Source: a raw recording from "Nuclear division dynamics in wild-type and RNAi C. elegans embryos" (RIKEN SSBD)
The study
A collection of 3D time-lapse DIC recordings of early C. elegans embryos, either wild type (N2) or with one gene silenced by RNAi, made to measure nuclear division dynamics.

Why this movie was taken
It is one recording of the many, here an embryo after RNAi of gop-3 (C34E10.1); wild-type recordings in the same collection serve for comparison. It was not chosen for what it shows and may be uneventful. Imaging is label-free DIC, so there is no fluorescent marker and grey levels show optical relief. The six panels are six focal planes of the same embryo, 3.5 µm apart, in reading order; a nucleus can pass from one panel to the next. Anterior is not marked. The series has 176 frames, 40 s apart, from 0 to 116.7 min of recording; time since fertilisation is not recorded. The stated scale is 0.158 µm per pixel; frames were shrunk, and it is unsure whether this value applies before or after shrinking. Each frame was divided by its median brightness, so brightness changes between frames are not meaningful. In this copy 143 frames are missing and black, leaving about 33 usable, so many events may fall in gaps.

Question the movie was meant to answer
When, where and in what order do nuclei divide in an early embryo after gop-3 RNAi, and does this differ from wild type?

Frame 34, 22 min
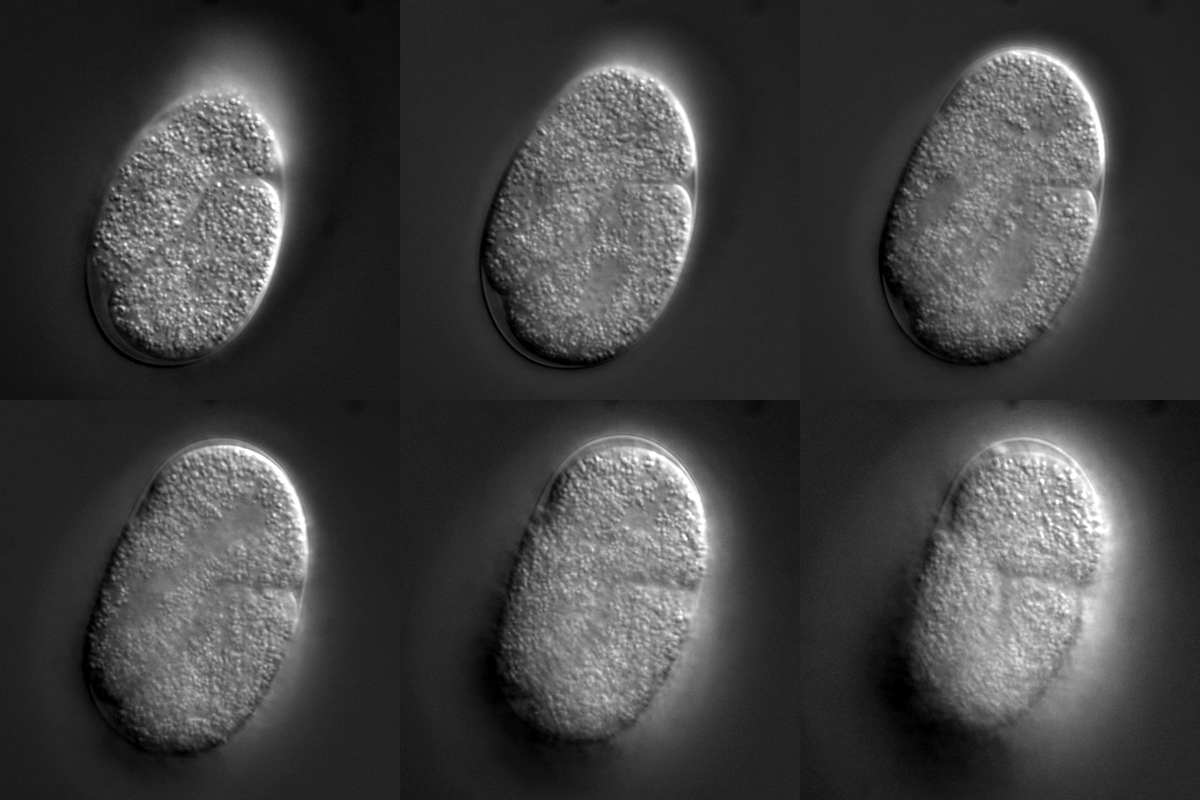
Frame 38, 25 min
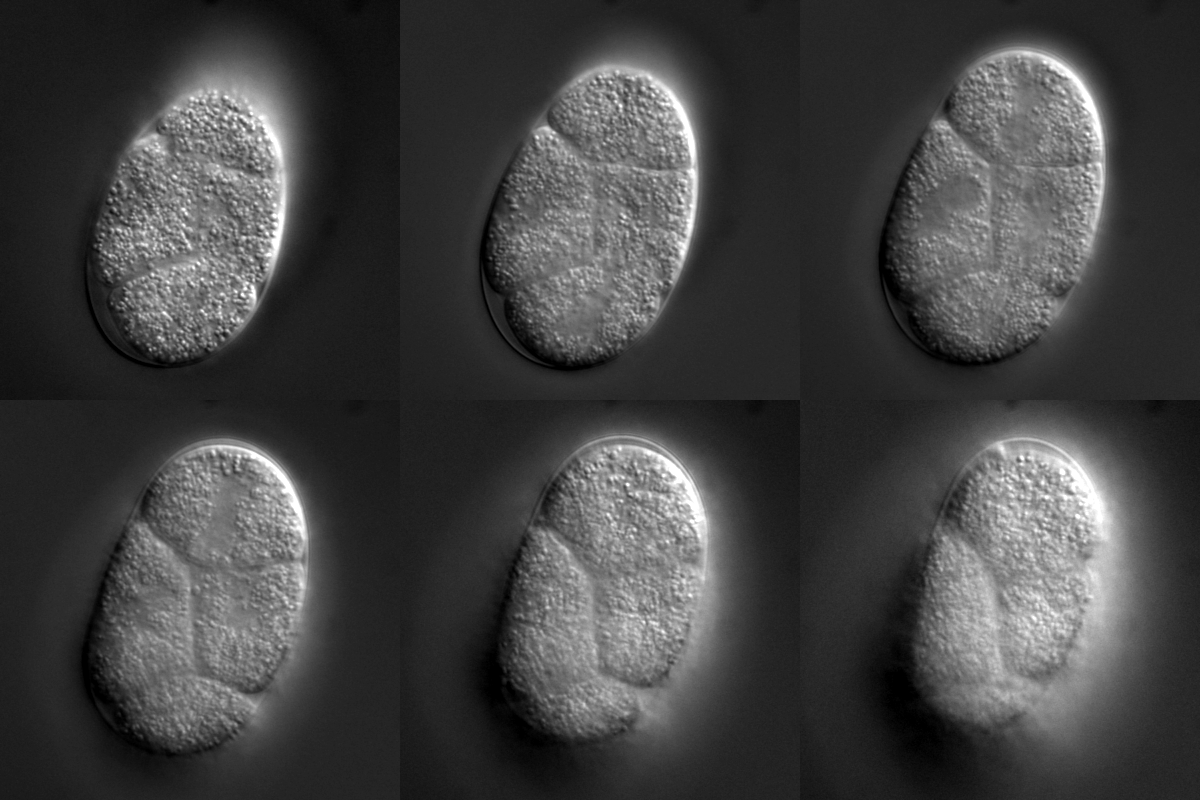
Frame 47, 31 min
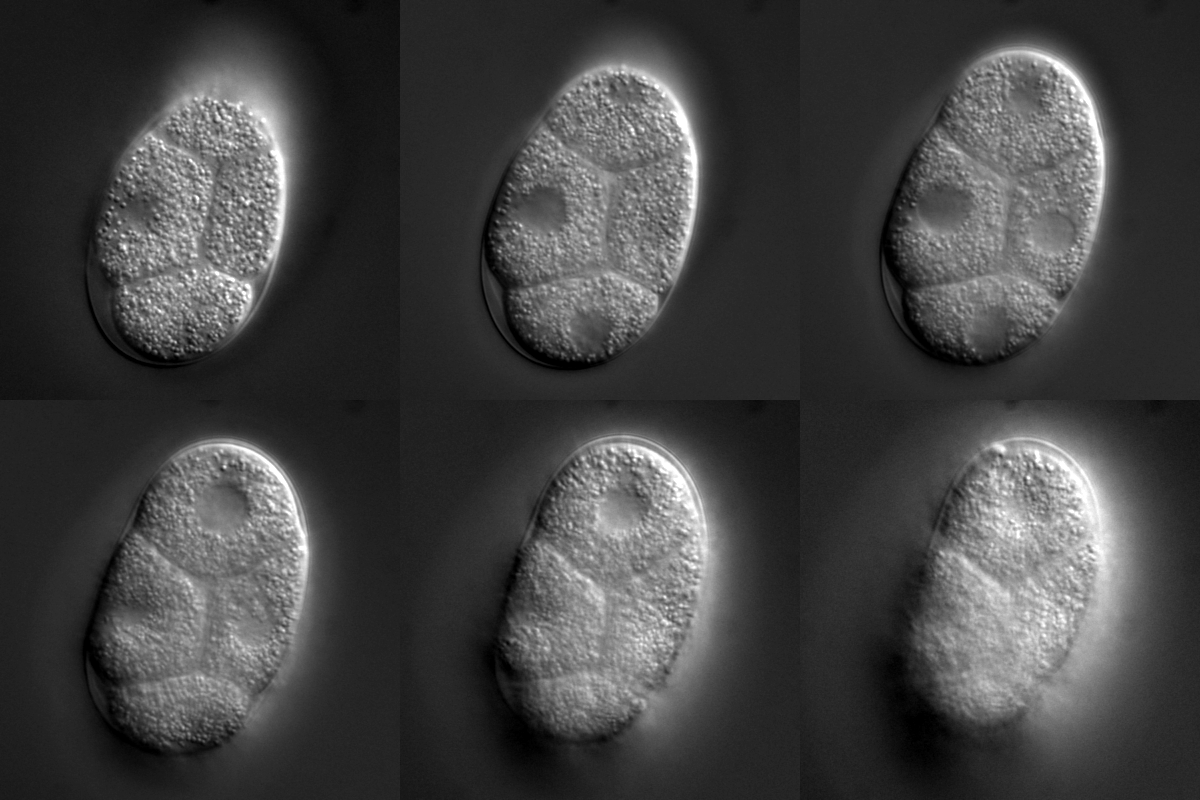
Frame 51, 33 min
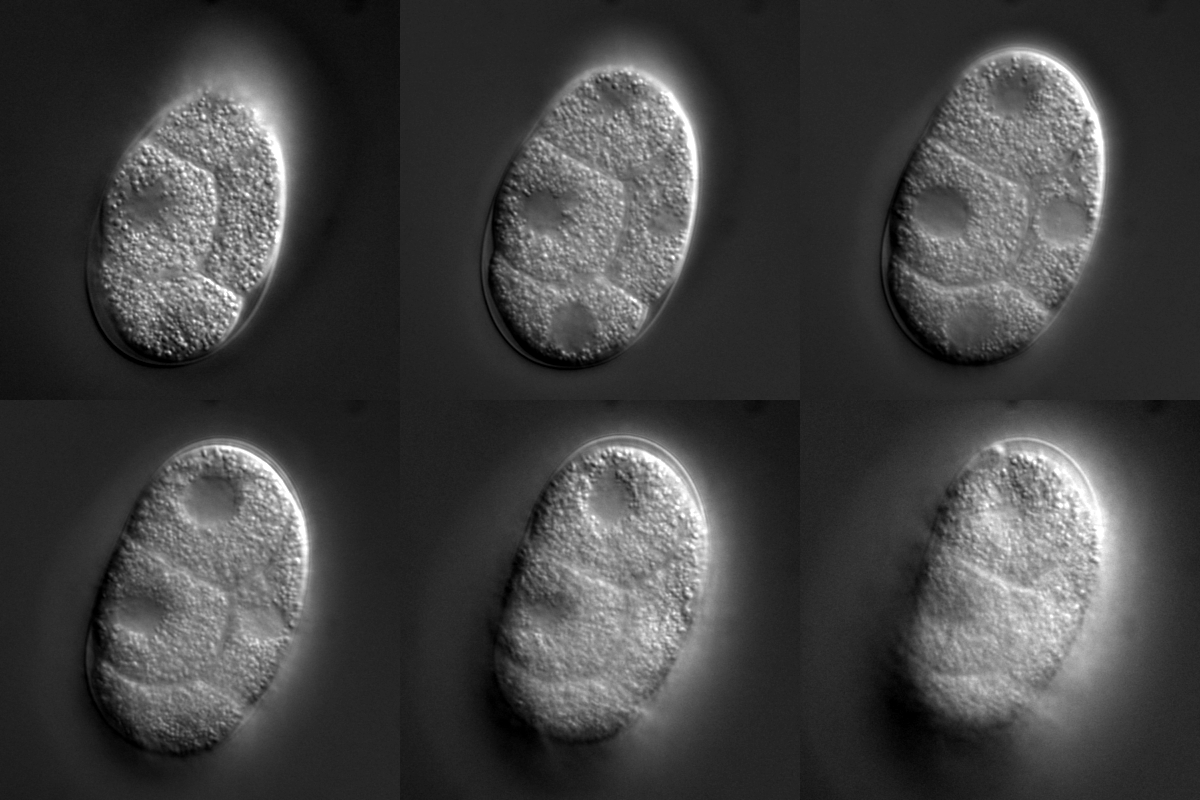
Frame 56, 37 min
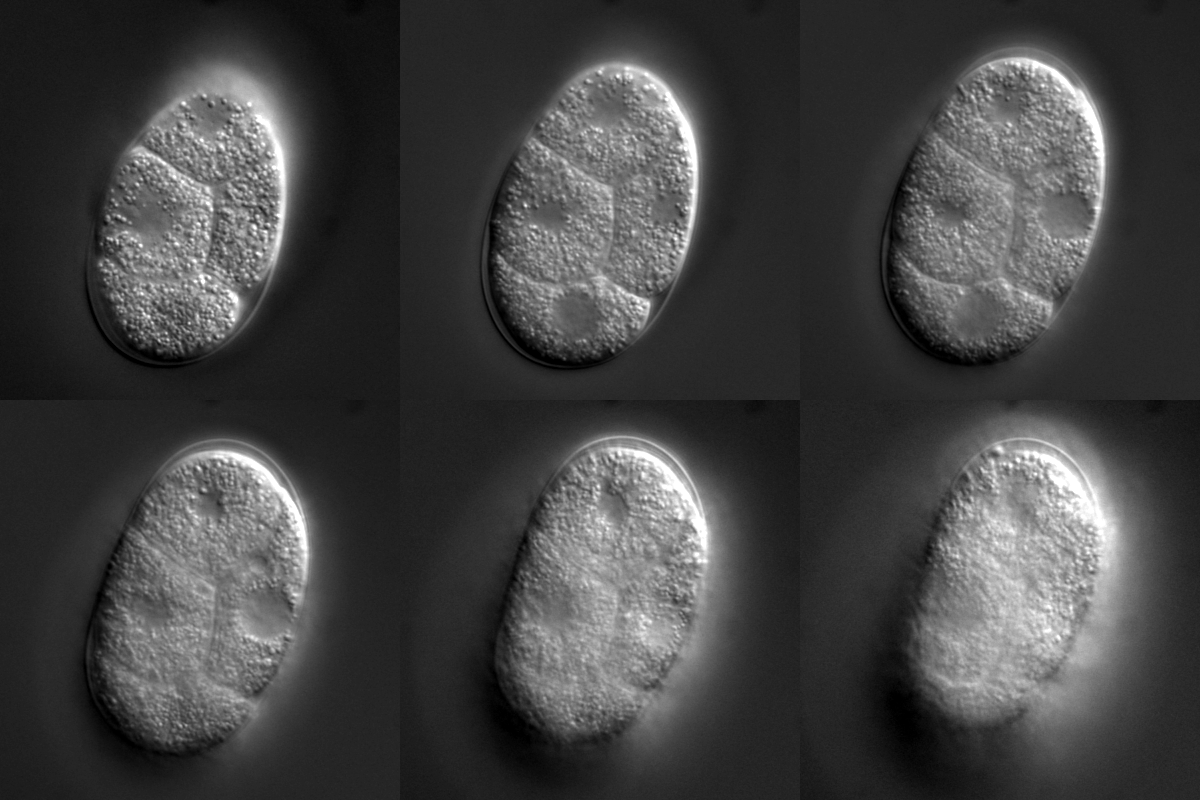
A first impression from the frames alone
Every measurable cycle runs about 20% long while division order is kept. Seen: after AB's division at 22-23 min, AB-lineage mitotic entries fall near 36, 53 and 72-75 min, giving intervals of about 13, 17-18 and 20 min. The notes give 11-12, 13-15 and 16-17 min for wild-type recordings in the same collection. The presumptive E daughters also wait about 50 min, against about 40 min in one wild-type recording. No arrest or change of order is visible. Established: GOP-3 is related to SAM50, which inserts mitochondrial outer-membrane proteins, and early cycles slow strongly with cooling. Inference: a global rate limit such as energy supply or temperature fits better than a lineage-specific checkpoint delay. The slowing is fairly secure, but its cause is not.

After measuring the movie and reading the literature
One gop-3 RNAi embryo runs about 20% slow
The single worm embryo filmed after gop-3 knockdown took about a fifth longer than each of four normal embryos' average to pass through its early AB-lineage divisions, but why is untested: a room under two degrees cooler would do the same, and no temperature is recorded.

What cannot be tested comes first. There is one gop-3 embryo, no control from its day, no recorded temperature and no measure of knockdown or ATP. The cause of any slowing is therefore open; only the slowing can be judged.

Seen. The early C. elegans AB lineage divides in near-synchronous rounds. In this embryo AB furrows at 22.0 min, the two AB cells lose their nuclear envelopes near 36.3, the four near 53.3 and the eight near 72.5. From furrow to the last of these takes 50.5 min, against 42.3, 44.7, 41.7 and 40.7 in the four wild types. So 1 of 1 gop-3 embryo is slower than 4 of 4 wild types, by a mean ratio of 1.19.

Could the excerpted data produce this? Only 33 of 176 frames survive, but the shortest span the gaps allow, 49.5 min, still exceeds every wild type. Planes 3.5 µm apart can blur the moment of breakdown, but equally in all movies. A wrong frame interval in the file is not excluded. Scoring was by one unblinded eye.

Against the wording "every cycle by 20%": the ratios are 1.27, 1.16 and 1.16; the shortest possible third interval falls inside the wild-type spread; the one-cell cycle, about 10% long, is not resolved from wild type. The E-cell clock was not verified. Visible order is AB, P1, AB daughters, EMS, P2, but EMS and P2 times were not compared with wild type because no pictures were returned. The claim is therefore kept for the AB lineage only. Embryo size is ordinary.

Inferred. A Q10 near 2.8 (PMC12394406) makes under 2 °C of cooling sufficient. By file name the gop-3 embryo dates from June 2004 and the wild types from February 2003, so RNAi and date are confounded. Against temperature, a paper with matching settings states 22 °C, the wild types agree closely across three dates, and the ratios are not clearly uniform. I put temperature or batch at about 60%, gop-3 at about 25% and generic RNAi, mounting or natural variation at about 12%.

Literature. The nearest paper opened, PMC4309120, already shows longer AB cycles with order kept, after ima-3 RNAi in small embryos. The record holds no result, and the collection's own paper was not found. What is left as new is a set of AB intervals for one gop-3 embryo: a sound measurement whose cause needs side-by-side controls at logged temperature.

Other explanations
1. gop-3 depletion slows the cycles, perhaps through mitochondria and energy supply (about 25%). For: GOP-3 as a SAM50 relative comes from the first reader's note and was not confirmed in a paper I opened; slow division is plausible after mitochondrial knockdown. Against or missing: one embryo, no knockdown, ATP or temperature measure.

2. Generic RNAi, mounting or maternal condition, or natural embryo variation beyond four wild types (about 12%). No other RNAi movie to test it.

3. Scoring, frame-gap or frame-interval artefact (about 3%). The A-D bounds argue against the first two (49.5 against at most 44.7 min). A wrong stated interval is not excluded: the record gives 40 s throughout, with no independent clock. A 48 s true interval would mimic the result.

4. Small embryo: not supported. Section area is within the wild-type range, and 030214_03 is about equal in size at normal speed.

5. Lineage-specific checkpoint delay: not favoured but not excluded, since P-lineage intervals were not compared with wild type.

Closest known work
Nearest opened: PMC4309120 (passages read). ima-3 RNAi embryos have longer AB cycles with division order kept to the 16-cell stage. Same: an RNAi embryo with slower AB cycles and kept order. Differs: small embryos, another gene, slowing that steepens with cell volume.

PMC12394406 (passages read): early embryonic cycles scale with temperature, Q10 about 2.8, C. elegans included. Same: global lengthening. Differs: temperature, not a gene.

PMC1175842 (passages read): matching recording method at 22 °C; no gop-3 timing in those passages.

PMC5058509 (abstract only): replication stress and checkpoint delay. Differs: stress- and cell-type-specific.

From memory, untested leads: genome-scale RNAi DIC screens report slow-pace classes including mitochondrial genes; the collection's own database paper covers RNAi of essential genes.

Left as new: only the AB-interval numbers for this one gop-3 embryo.

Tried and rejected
- Frame-gap artefact: rejected for A-D by bounds; not for C-D alone.
- Small embryo: rejected by section area.
- Heterogeneous wild types: A-D SD is 1.7 min in four embryos; the slowest, 44.7, is still below 49.5.
- Equal slowing of every cycle: not established (1.27, 1.16, 1.16; one-cell about 1.1, unresolved).
- E daughters, 50 against 40 min: not tested, not kept.
- EMS and P2 against wild type: attempted, no pictures returned, not claimed.
- Literature link of gop-3 to division timing: searches 21, 22, 27, 28, 29, 37 gave nothing direct; titles and abstracts only, so weak evidence of absence.

